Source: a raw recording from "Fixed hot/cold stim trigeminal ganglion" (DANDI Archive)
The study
Larval zebrafish with a nuclear calcium indicator in their neurons are imaged by two-photon microscopy while flowing water is warmed and cooled in a fixed sequence, to ask how neurons of the trigeminal ganglion (somatosensory neurons of the head) respond to hot and cold.

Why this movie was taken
It is one of several planes (index 5) from fish 45, 6 days post fertilisation, nac -/-; Elavl3-H2B:GCaMP6s, each with its own run. Nobody chose it for what it shows. Nuclei brighten as calcium rises. The plane is aimed at the trigeminal ganglion but may include neighbouring brain and ganglia; no structure is labelled. 'vglut' in the file name may mean a second label. Single greyscale panel, 0.434 µm pixels, 0-1073 s, 198 frames, 5.4 s averaged per frame, so brief events are blurred. Fixed contrast; no motion or bleaching correction. Sideways or depth shifts can mimic activity. Water: about 24 °C at 30 s, 18.6 at 79 s, 25 at 107 s, 30 at 163-176 s, 28.7 at 196 s, 33.5 at 227 s, 32 until 317 s, 18 at 415-499 s, 25 at 544-627 s, 32 at 661-738 s, 25 to 24 at 809-869 s, 18 at 921-972 s, 28.5 at 1009-1023 s, 25.4 at 1053 s, 31 at 1073 s.

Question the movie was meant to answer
Does fluorescence of individual nuclei change with water temperature or its direction of change, and if so which nuclei and when, as distinct from tissue movement?

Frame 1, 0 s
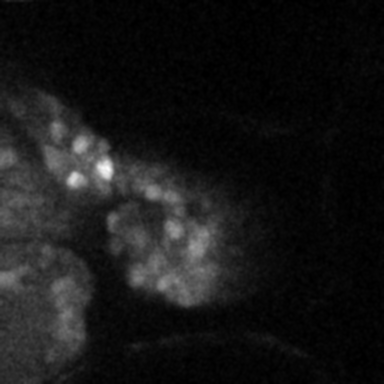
The trigeminal ganglion holds the somatosensory neurons of the head. Each sends one branch to free endings in the skin and another into the hindbrain, so water temperature at the skin becomes firing that the brain can use. In vertebrates, heat and cold open thermosensitive channels, including TRP family members, in subsets of these endings; spikes then admit calcium, which spreads into the nucleus, where H2B-GCaMP6s reports it with a slow rise and decay. The warming and cooling sequence will test whether individual neurons follow absolute temperature, its direction of change, or neither.

Here, brain tissue with densely packed nuclei lies along one side, and outside it sit two groups of cells joined by a narrow bridge: a small cluster close to the brain and a larger, more lateral one whose nuclei surround darker areas, perhaps fibres or unlabelled cells. Both are probably cranial sensory ganglia, possibly parts of one trigeminal complex, but a neighbouring lateral-line ganglion cannot be excluded.

At the start, with water probably near 24 °C, three nuclei in the small cluster outshine the rest, while most are dim to moderate. Those three may have high resting calcium, ongoing firing or simply more indicator; one frame cannot tell, so they set the baseline.

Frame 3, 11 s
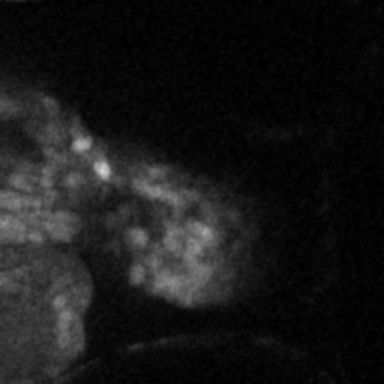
The fish's head is settling to a different depth relative to the imaging plane, so these 11 s say little about how its neurons are firing. Structure changes everywhere at once: rows of packed nuclei come into view in the adjacent brain, while in the lateral group nuclei along the brain-facing edge fade and a rounded one sharpens nearby. Calcium could dim or brighten a nucleus, but it would not redraw tissue outlines across brain and ganglia together.

Of the three bright nuclei in the small cluster, the one nearest the brain drops to near background, mostly within the first 5 s, probably because its cell leaves the plane. The outer two persist; one brightens at 5 s and both are dimmer by 11 s, which partial movement out of focus can explain. Their persistence cannot separate sustained calcium from high indicator content. The first frame therefore cannot serve as the baseline I proposed; that must wait until the tissue holds still.

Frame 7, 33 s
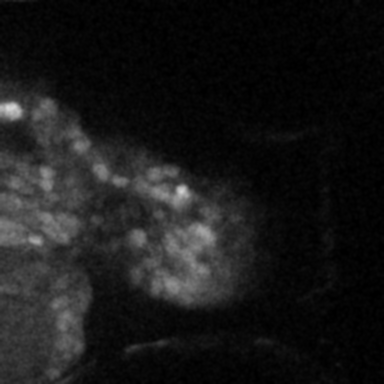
Individual neurons begin to change calcium on their own schedules once the head has settled. Until about 27 s the two bright neurons in the small cluster fade while keeping their places, but the whole tissue is still sliding through the plane over those same seconds and both level off when it stops. Defocus could therefore produce much of the fade, especially in the outer one; calcium clearing after earlier firing, or high indicator content passing out of focus, cannot be told apart from it.

Two other nuclei move the opposite way, and both do so as the tissue comes to rest. One beside the brain, at the edge of the imaged area, jumps from faint to very bright between 22 and 27 s and stays bright; one on the outer margin of the lateral group brightens at 33 s, as a small bridge nucleus starts to rise. Nearby tissue changes little by then, so bursts of firing are likelier than entry into the plane. The water has only slipped from 24.5 to about 23.5 °C, so mild cooling is a possible trigger, but with no repeat yet none of these cells can be called temperature-driven.

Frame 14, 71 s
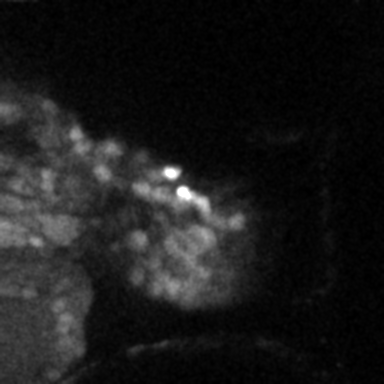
A few neurons on the outer margin of the lateral group probably fire as the water cools toward 18.6 °C. Between 44 and 54 s two nuclei and an adjoining elongated one brighten sharply, and the two stay very bright to 71 s, while the deeper nuclei of the same group barely change. Such selective, sustained calcium would suit cold-sensitive neurons; mammals use TRPM8 for cooling, but teleost fish have lost it (PMC8857925), so the channel here is unknown.

Other cells join more briefly or later. A small bridge nucleus climbs to a peak at 44 s, near 22 °C, and is dim by 54 s while the larger nucleus beside it hardly changes, so a short burst fits better than leaving the plane. By 65-71 s further nuclei brighten on the bridge and at the lateral tip, and the upper small-cluster neuron starts to rise. Brain texture and the rounded nucleus between brain and ganglion stay nearly the same throughout, so drift is a weaker rival here, although slight local tilt could help reveal the newcomers.

The outer-margin nucleus noted at 33 s had faded by 38 s, but one of the bright pair now occupies its place, perhaps the same cell. The nucleus at the brain's edge fades after 44 s. Later coolings must test the link.

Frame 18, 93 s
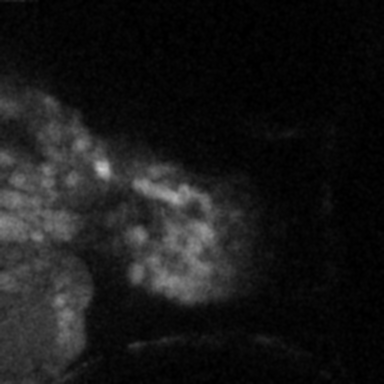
The proposed cold-responsive neurons lose their calcium signal as the water turns from its 18.6 °C minimum at 79 s back toward 25 °C. The two bright outer-margin nuclei hold through 76 s and fall steeply after 82 s; at 93 s they are hardly brighter than their neighbours. The upper small-cluster neuron, which had begun to rise at 71 s, peaks at 76-82 s and is back at its earlier level by 93 s, so the small cluster probably also holds a cold-driven cell. This would fit firing that ends on rewarming, with calcium clearing from the nucleus over several seconds.

The tissue also changes depth from about 82 s, however. The outermost small-cluster nucleus brightens, the lateral-tip nucleus fades and the deeper nuclei are redrawn together, so part of the margin's fall could be defocus. Loss of the upper small-cluster signal is harder to explain this way, because its close neighbours remain visible.

If temperature itself moves the head or mount, drift would repeat with each cooling, so repetition alone, which I proposed as the test, will not suffice: recognisable neighbours must also stay in focus.

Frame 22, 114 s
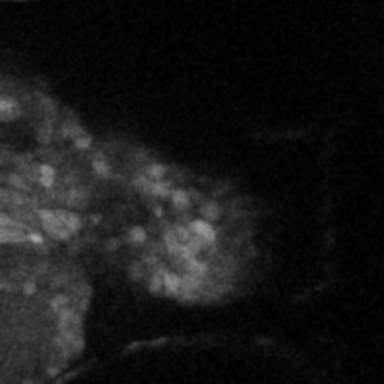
The fish's head is probably still moving through the imaging plane as the water rewarms to about 25 °C, so most changes here reveal different cells rather than altered firing. The elongated signal on the lateral group's outer margin dims from 98 s and by 114 s gives way to separate rounded nuclei. Small nuclei also appear between brain and ganglion, a brain-facing ganglion nucleus fades, and packed brain nuclei gain sharper borders. What I called one elongated nucleus may therefore have been several, or a cell now out of plane.

The bright outermost neuron of the small cluster dims modestly to 109 s, then drops sharply by 114 s while its inner neighbour stays visible. Its brightness rose as the tissue shifted one way at 87-93 s and falls in step with the shift back, so its nucleus slipping out of focus is the likelier explanation and firing that ended near 25 °C is not needed.

The proposed cold-responsive cells show no renewed signal. At 103-109 s, before the margin is fully redrawn, those nuclei are already dim with the water at 24-25 °C, which modestly supports firing having stopped.

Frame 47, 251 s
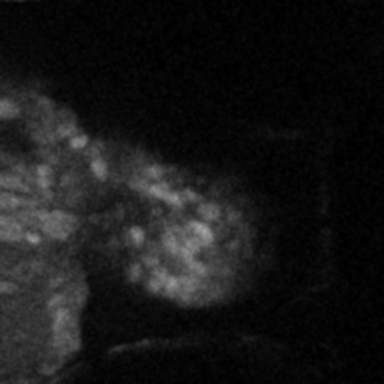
The head seems to rock back and forth in depth as the water warms, yet several neurons flare briefly against that movement. An elongated nucleus between brain and lateral group is clear at 158, 229 and 251 s but weak or missing at 136, 185 and 207 s, when small deeper nuclei reappear instead. The drift is therefore partly reversible, perhaps coupled to heating with a delay.

On the outer margin, one nucleus brightens from about 202 to 212 s and fades by 223 s, as another farther out flares at 218-229 s, while the water climbs from about 30 to 33.5 °C. These are the best hints of warming-driven firing there, but the outer cell's place had also flared at 142 s, near 25 °C, so occasional bursts are equally possible.

The deeper ganglion, quiet in the first cooling, flashes at 223 s in 33 °C water: one nucleus becomes very bright and several neighbours rise with it, then all return to baseline by the next frame. The brain, the rounded nucleus and the rest of the ganglion do not dim or shift, so synchronous firing is likelier than movement, though so quick a fall is surprising for a nuclear sensor.

Two nuclei in or beside the brain flare at 136 s; brief firing or depth could explain that.

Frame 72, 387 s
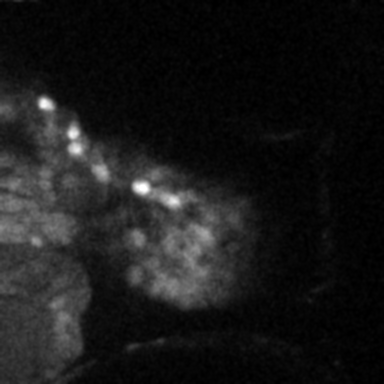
Several ganglion neurons, and one at the brain's edge, probably fire as the water cools from about 32 °C toward 18 °C. From about 359 s, near 26 °C, the brain-edge and innermost margin nuclei begin to rise, followed by the two small-cluster neurons, and all are much brighter by 387 s. Focus barely changes until about 376 s, by which time most of the rise has happened, so entry into the plane is a weak explanation. The rounded nucleus between brain and ganglion stays steady, as do most deeper nuclei.

The direction of change seems to matter: at about 25 °C these nuclei are climbing now, whereas they were dim at about 109 s when the water had just rewarmed to the same temperature. They are therefore probably not reading absolute temperature alone.

During the preceding warm hold no neuron stays bright, but the deep ganglion flashes again as a group, weakly at 261-267 s and strongly at 310 s, each time at about 32 °C and with the brain unchanged. Heat, or movement that heat provokes, may drive these bursts. A separate margin nucleus flares at 349 s, early in the ramp, and is dim again within two frames, apart from the sustained risers.

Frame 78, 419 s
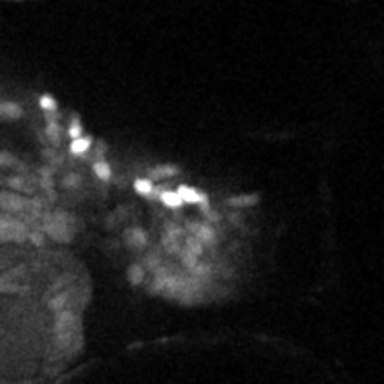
More neurons on the lateral group's outer margin probably join the cooling response as the water reaches 18 °C. The innermost margin nucleus stays bright, the next rises sharply by 392 s, and its lateral neighbour climbs from 392 to about 409 s. This staggering could reflect different cooling thresholds, or calcium accumulating at different rates. Deeper ganglion nuclei hardly brighten, so the signal is selective.

Two bridge nuclei behave differently: they flare together at 398 s, near 20.5 °C, and fade by about 409 s, while the nucleus beside them keeps its brightness and shape. A bridge nucleus at one of these places flared just as briefly near 22 °C in the first cooling, so a short burst during falling temperature is well supported; a cell that signals only the change would behave this way.

The tissue holds its depth from 392 s onward, so drift explains little of this interval. An elongated nucleus emerges at the lateral tip, as one did in the first cooling, and the inner small-cluster signal abruptly widens at 419 s as an adjoining cell probably fires too. With the 18 °C hold barely begun, persistence in steady cold remains untested.

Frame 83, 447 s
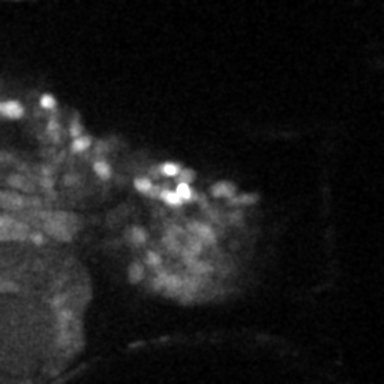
Steady cold probably does not hold all the responding neurons at the same level: with the water at 18 °C throughout, some lose calcium signal while others stay high. In the small cluster, one of the pair dims by about 430 s and the other stays very bright until 436 s, then falls clearly by 447 s. The innermost outer-margin nucleus also declines from about 436 s, yet its two bright neighbours and the brain-edge nucleus largely persist. This would suit a mix of adapting neurons, driven mainly by cooling, and more sustained ones that signal cold itself. The adjacent bridge nucleus and a rounded brain-facing ganglion nucleus barely change, which argues against defocus alone.

Other cells rise late. A nucleus at the edge of the imaged area, perhaps the one noted at 33 s, jumps by 430 s without a temperature change, and one above the margin pair climbs steadily to 447 s. The latter is doubtful, because new nuclei emerge beside it and near the lateral tip, and the lateral margin signal narrows, indicating local depth drift.

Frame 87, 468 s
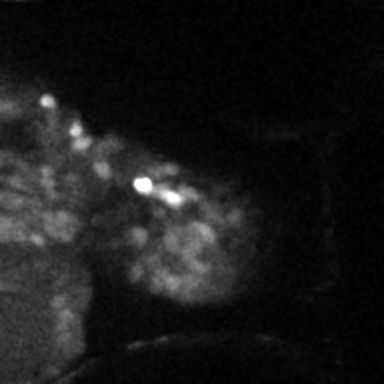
Two neurons probably raise their calcium again although the water stays at 18 °C, so cold-evoked firing may come in bouts. The innermost outer-margin nucleus climbs from 452 s and is the brightest cell in view by 463-468 s, while its middle neighbour stays bright and the adjacent bridge nucleus and rounded brain-facing ganglion nucleus hold their shape. The dimmer of the small-cluster pair also brightens, clearly by 463 s. The innermost cell's earlier decline therefore no longer supports simple adaptation; intermittent firing or focus drift fits better.

The lateral nucleus of the margin trio and the one above it fall steeply after 452 s and are dim by 463-468 s. Calcium clearing as their firing adapts is possible, but the lateral-tip nuclei and a small brain-facing nucleus fade alongside them, so a local tilt out of plane may explain much of it. The nucleus at the edge of the imaged area also dims, ending a rise that began in steady cold. The brain-edge nucleus dips too, losing about a quarter of its displayed brightness by 458 s before starting to recover. Only the middle margin nucleus still looks sustained in cold.

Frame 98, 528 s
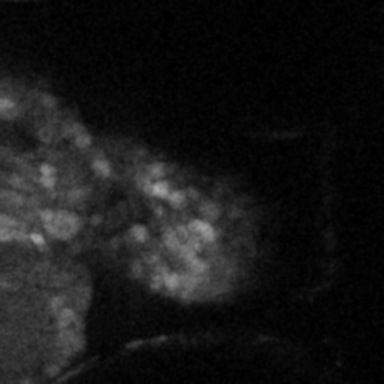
Cold-responsive neurons probably stop firing as the water rewarms from 18 °C toward 25 °C, letting nuclear calcium clear. The brain-edge nucleus peaks near 490 s, is weaker by 507 s and has almost vanished by 517 s; the lateral and upper margin nuclei fall from about 501 s, the rest of the margin by 528 s, and the brighter small-cluster nucleus follows. The bridge nucleus and rounded brain-facing ganglion nucleus stay clear and the tissue keeps nearly the same depth from 474 to 517 s, making this better evidence than the first rewarming at 79-93 s.

During the hold, activity passes between cells while focus is steady. The innermost margin nucleus drops between 479 and 490 s as the lateral and upper ones brighten again, so their earlier fall was not lasting adaptation. A nucleus between the innermost and middle positions surges between 490 and 496 s, just before warming starts at 499 s, so cold rather than early warming probably triggers it; it stays bright to 512 s, then falls. The middle one has dimmed, so it was not fully sustained.

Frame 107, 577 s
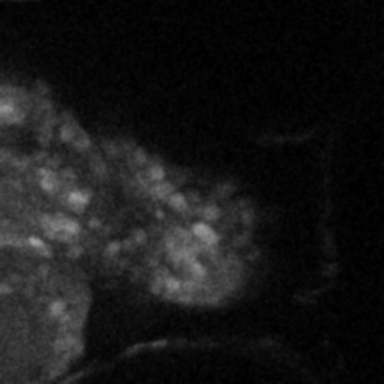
The ganglion's cold-responsive neurons probably stay quiet as the water reaches and holds 25 °C, and the head then slips to another depth. The brightest outer-margin nucleus keeps dimming to 545 s while the bridge nucleus and the rounded brain-facing nucleus hold their shape, which supports calcium clearing once the cold drive ends.

Between 545 and 556 s both of those reference nuclei fade together, smaller nuclei appear near the brain-facing one, and the elongated nucleus between brain and ganglion emerges, as it did during earlier warming. It then strengthens to 577 s. Reciprocal changes on this scale fit displacement, perhaps a delayed thermal shift of head or mount, better than firing. After that, low margin signal is weaker evidence of silence.

One nucleus at the outer edge of the near-brain tissue flares at 566 s and is dim again by 577 s, while its neighbours keep their places. A brief burst, unrelated to any temperature change, is plausible, but a single occurrence is tentative.

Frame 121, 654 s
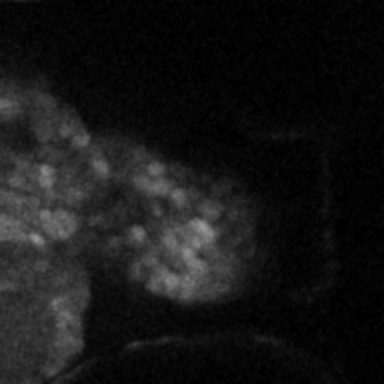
Little in view suggests that warming drives these neurons: as the water leaves 25 °C after 627 s and climbs toward 32 °C, no outer-margin nucleus brightens clearly by 654 s. The margin brightening seen at 207 s is therefore not reproduced so far, although that cell may not be in plane.

The main change is the head drifting back. The elongated nucleus between brain and ganglion fades by 605 s while the rounded one beside it sharpens, and the bridge nucleus gradually returns. This reversal begins while water is still held at 25 °C, as expected if tissue displaced by the preceding warming relaxes once the temperature steadies, though slow mechanical relaxation of another origin is possible.

A bright near-brain nucleus drops mostly between 588 and 605 s, then more slowly, nearly vanishing by 654 s. Calcium clearance is possible, but its timing matches the depth shift. A nucleus at the very edge of the imaged area peaks around 605 s and dims by 626 s. It lies a few micrometres from the cell that fired there earlier and changes while the tissue is returning, so it may be a neighbour or a change of focus and is weak evidence of another burst.

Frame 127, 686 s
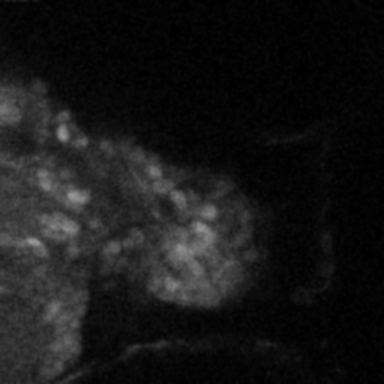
The fish's head slips to another depth as the water reaches and holds about 32 °C, and a group of deep ganglion neurons then flashes. The bridge nucleus fades mostly between 664 and 670 s, and the rounded one between brain and ganglion gives way to an elongated pair by 675 s, a swap also seen after earlier warmings, which supports delayed thermal displacement of head or mount.

Outer-margin nuclei become more separate, and the most lateral one is clearer, but none rises strongly, so the 207 s warming hint remains unconfirmed. One nucleus at the near-brain edge brightens sharply by 681 s and stays bright. Firing is possible, but a neighbour appears above it, so entry into the plane competes.

At 681 s several deep ganglion nuclei brighten together for a single frame. No part of the ganglion dims and the brain beside it is unchanged, unlike the redrawing seen in depth slips, so near-synchronous firing is likelier. The same region flashed at 223, 261-267 and 310 s, also at 32 °C or above. Loss within one 5.4 s frame is quick for calcium clearing from nuclei, so a brief local movement is not excluded. The trigger could be heat, or movement of the fish that heat makes more frequent.

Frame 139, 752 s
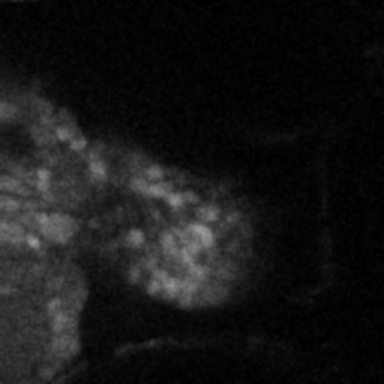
The head slowly settles back in depth while the water is still about 32 °C, and the deep ganglion flashes once more as a group. From about 708-719 s the rounded nucleus between brain and ganglion sharpens as the pair beside it fades, and the bridge nucleus returns by 752 s. The same reversal followed the slip at 25 °C, which suggests that each warming displaces the tissue and it then relaxes during the hold.

At 708 s several deep ganglion nuclei brighten together and are much dimmer in the next frame, as at 681 s. The brain is unchanged, nothing in the ganglion dims, and several of the same places light up each time, so shared brief firing is likelier than movement. With the earlier flashes, this makes five occasions, all at 32 °C or above: a repeatable association with heat, though the direct trigger could be struggles or water movement.

Otherwise no neuron shows a sustained response to steady heat. Near the brain, one bright nucleus fades out by 730 s and the edge nucleus that flared at 681 s dims slightly; both match the depth return. A lateral margin nucleus is clear from 708 to 730 s, then weakens, by either firing or passage through the plane. Cooling has begun since 738 s, but no margin neuron yet rises steeply.

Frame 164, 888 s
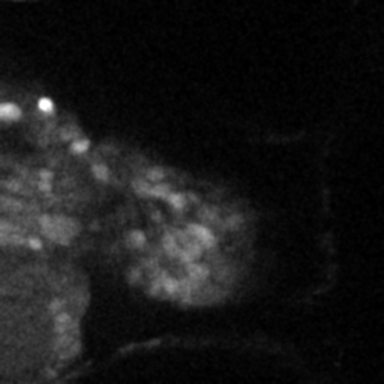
Neurons of the small cluster and beside the brain probably fire in sequence as the water leaves 24 °C and cools toward 18 °C. The lower small-cluster neuron starts to rise at 866 s, becomes by far the brightest cell in view at 871-882 s, with the water still at 24 to 22.7 °C, and has dropped by 888 s. As it peaks, the nucleus at the brain's outer edge climbs and takes over as brightest at 888 s, and the one at the edge of the imaged area, which had already flared alone at 855 s, lights again. The rounded nucleus between brain and ganglion and the deeper nuclei look much the same, so calcium entry explains this better than drift. A short burst at the start of cooling suits a cell that signals the change rather than the cold itself.

The earlier, slower cooling from 32 to about 25 °C brought weaker changes. The brain-edge nucleus and the outer small-cluster nucleus brighten to about 817 s and ease back by 844 s. A nucleus toward the bridge peaks around 833-844 s, but the tissue shifts depth then, so focus probably accounts for it. Outer-margin neurons have not risen clearly by 888 s, except for one that brightens modestly at 844 s.

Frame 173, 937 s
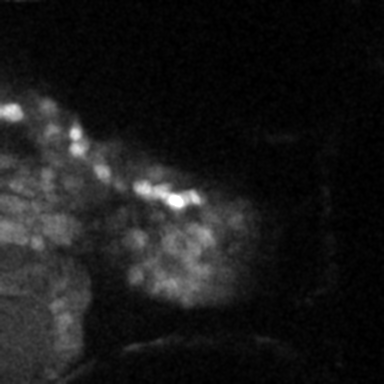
A chain of neurons on the lateral group's outer margin probably fires as the water completes its fall to 18 °C and then stays cold. These nuclei change little until 904 s, near 20 °C, rise clearly by 915 s and keep brightening to 937 s, well into the hold. In the second cooling the margin was already climbing near 25 °C, when the water was falling faster from 32 °C, so a fixed cold threshold does not explain the timing. A slower ramp after a minute near 24 °C may let these neurons adapt, or different cells may be responding; slow calcium build-up in the nucleus would also delay the signal.

The rounded nucleus between brain and ganglion holds its place, and deeper ganglion nuclei only soften, so drift is a weak explanation for this third margin response to cooling. The bridge nucleus does brighten modestly, so focus may contribute. In the small cluster, the upper neuron rises from 893 to 904 s and stays bright; the lower, spent after its early burst, slowly recovers. The nucleus at the edge of the imaged area stays bright throughout.

The brain-edge neuron fades after 899 s and is dim by 937 s, despite continuing cold. If it is the cell that stayed bright during the earlier hold, its sustained cold response is not reproducible; adaptation or loss of focus could explain the fall.

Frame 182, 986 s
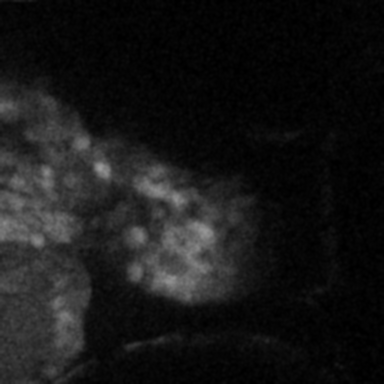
Cold-responsive neurons keep passing activity among themselves during the 18 °C hold, then fall quiet as it ends. On the lateral group's outer margin, the brightest nucleus at 937 s dims while its inner neighbour surges by 948-953 s. In the small cluster, the upper neuron fades after about 948-953 s as the lower climbs to a peak near 959 s. Depth is steady meanwhile, so these exchanges are probably real. A similar margin surge began just before the earlier hold ended; this one begins well inside the hold, so it favours cold over early warming as the trigger, though the cell may differ.

The margin signal is already falling at 970 s, around the end of the hold, so adaptation or a finished bout may start the decline; rewarming after 972 s probably completes it. The lower small-cluster neuron stays bright until 970 s, then drops steeply. The bridge nucleus and the rounded one between brain and ganglion persist, which supports calcium clearance, although sharper deeper nuclei indicate slight refocusing. The nucleus at the edge of the imaged area fades throughout, with no clear tie to rewarming.

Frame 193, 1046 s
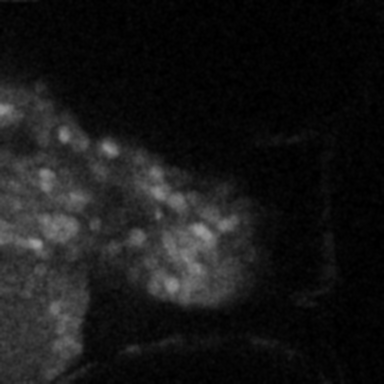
The ganglion's neurons probably stay quiet as the water warms from 18 to about 28.5 °C, and then the head slips to another depth. Up to 1024 s no neuron brightens clearly: the outer-margin nuclei soften further and the bridge nucleus dims only slightly, while the rounded nucleus between brain and ganglion keeps its shape. Residual calcium clearing after the cold fits this. The third rewarming from cold therefore passes without a convincing response, and the deep ganglion does not flash at 28.5 °C, as it had done at 32 °C and above.

The slip begins by 1035 s, when the bridge nucleus weakens and a faint one appears above it. By 1046 s that newcomer is very bright, separate nuclei stand out along the margin, the lateral tip and the brain edge, and a brain-facing ganglion nucleus has vanished. Slight cooling toward 25.4 °C could drive some of them, but so many outlines are redrawn that entry into the plane is likelier. The slip comes about 45 s after the middle of the warming ramp, as the earlier ones did, so heating probably displaces the tissue with a delay.

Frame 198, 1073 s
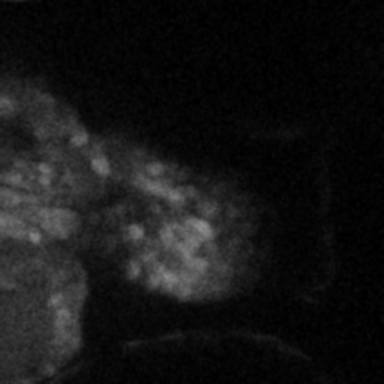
The head drifts back toward its earlier depth, and no ganglion neuron shows a convincing response as the water warms from 25.4 °C at 1053 s to 31 °C at 1073 s. The bright newcomer above the bridge dims by 1051 s and is gone by 1057-1062 s, while the bridge nucleus below it gradually sharpens. A brain-facing ganglion nucleus also reappears as the lateral-tip nuclei fade and the separate margin nuclei blur into a streak, so this exchange supports passage through the plane over firing. The fading brain-edge nucleus could include calcium clearance, but its neighbour sharpens.

This return occurs during warming, but it follows the cooling that began at 1023 s. That fits a displacement lagging temperature change by about 45 s, the pattern over most of the run.

Across the run, the best evidence is for cold-associated activity in some outer-margin and small-cluster neurons, which falls on rewarming. Their identity across cycles is uncertain. Heat brings no sustained rise, but the deep ganglion flashes briefly as a group on five occasions, all at 32 °C or above; whether these cells sense heat or the movement it provokes is open.

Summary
Trigeminal neurons carry temperature signals from skin endings to the hindbrain; their firing admits calcium, which nuclear GCaMP reports slowly. Here, some neurons on the outer margin of the lateral group, probably a sensory ganglion, and in the small cluster near the brain became active around each cooling. In the first, margin nuclei brightened at 44-54 s and the upper small-cluster neuron at 71-82 s; all had faded by 93 s, partly amid depth drift. In the second, cells rose from about 359 s, took turns being brightest through the 18 °C hold, and dimmed at 501-528 s on rewarming. In the third, the lower small-cluster neuron burst at 871-882 s, brain-edge, upper small-cluster and margin cells followed to 915 s, activity was again exchanged, and signals were falling by 970-986 s. Warming brought no sustained rise, but several deep ganglion nuclei flashed together at 223, 261-267, 310, 681 and 708 s, always at 32 °C or above. The head repeatedly slipped in depth (0-27, 545-577, 664-686 and 1035-1046 s), mostly about 45 s after warming, so many other changes were cells crossing the plane.

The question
Partly, yes. Some outer-margin, small-cluster and brain-edge nuclei probably respond to cold or cooling. With the tissue at matching depth, they are bright at 392-441 s (21 to 18 °C) and dim at 828-850 s (about 24.7 °C), while the rounded reference nucleus between brain and ganglion looks alike. Direction matters too: near 25 °C they climb at 365 s, as water falls quickly, but stay dim at 109 and 545 s after rewarming. Surges inside the holds, at 496 and 948 s, show that falling temperature is not required. The margin rose near 25 °C in the second cooling but near 20 °C in the third, so no single threshold fits. The deep-ganglion flashes are associated with heat but may reflect movement; brain and reference nuclei do not shift during them. Cell identity across cycles is uncertain.

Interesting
1. Neurons hand activity to one another during steady cold (479-512 and 937-970 s), when depth is stable. This could mean firing in bouts, or uneven cooling of their skin fields. Moderate confidence. Fast volumetric imaging with a second, calcium-independent nuclear label would test it.

2. Cold-associated cells line the outer margin, while the deeper ganglion stays out of the cold response and flashes as a group in hot water. The two may be different ganglia, since the trigeminal ganglion lies close to the anterior lateral line ganglion (PMC10423815), or different sensory types. The flashes recur in neighbouring planes of this fish, mostly when hot, but in another larva similar ones also occur in cool water, so struggles or flow may be the direct trigger. Moderate confidence in the split, low in its cause. Subtype labels and tail tracking would test it.

3. A nucleus at the edge of the imaged area brightens strongly at 27-54, 430-447, 855 and 882-950 s, always in water at about 24 °C or below, though not with every cooling and sometimes in steady cold. It may be an irregularly firing cool-associated cell. Low confidence, because it may not be one cell. Repeated cooling steps, with controlled flow, would test it.

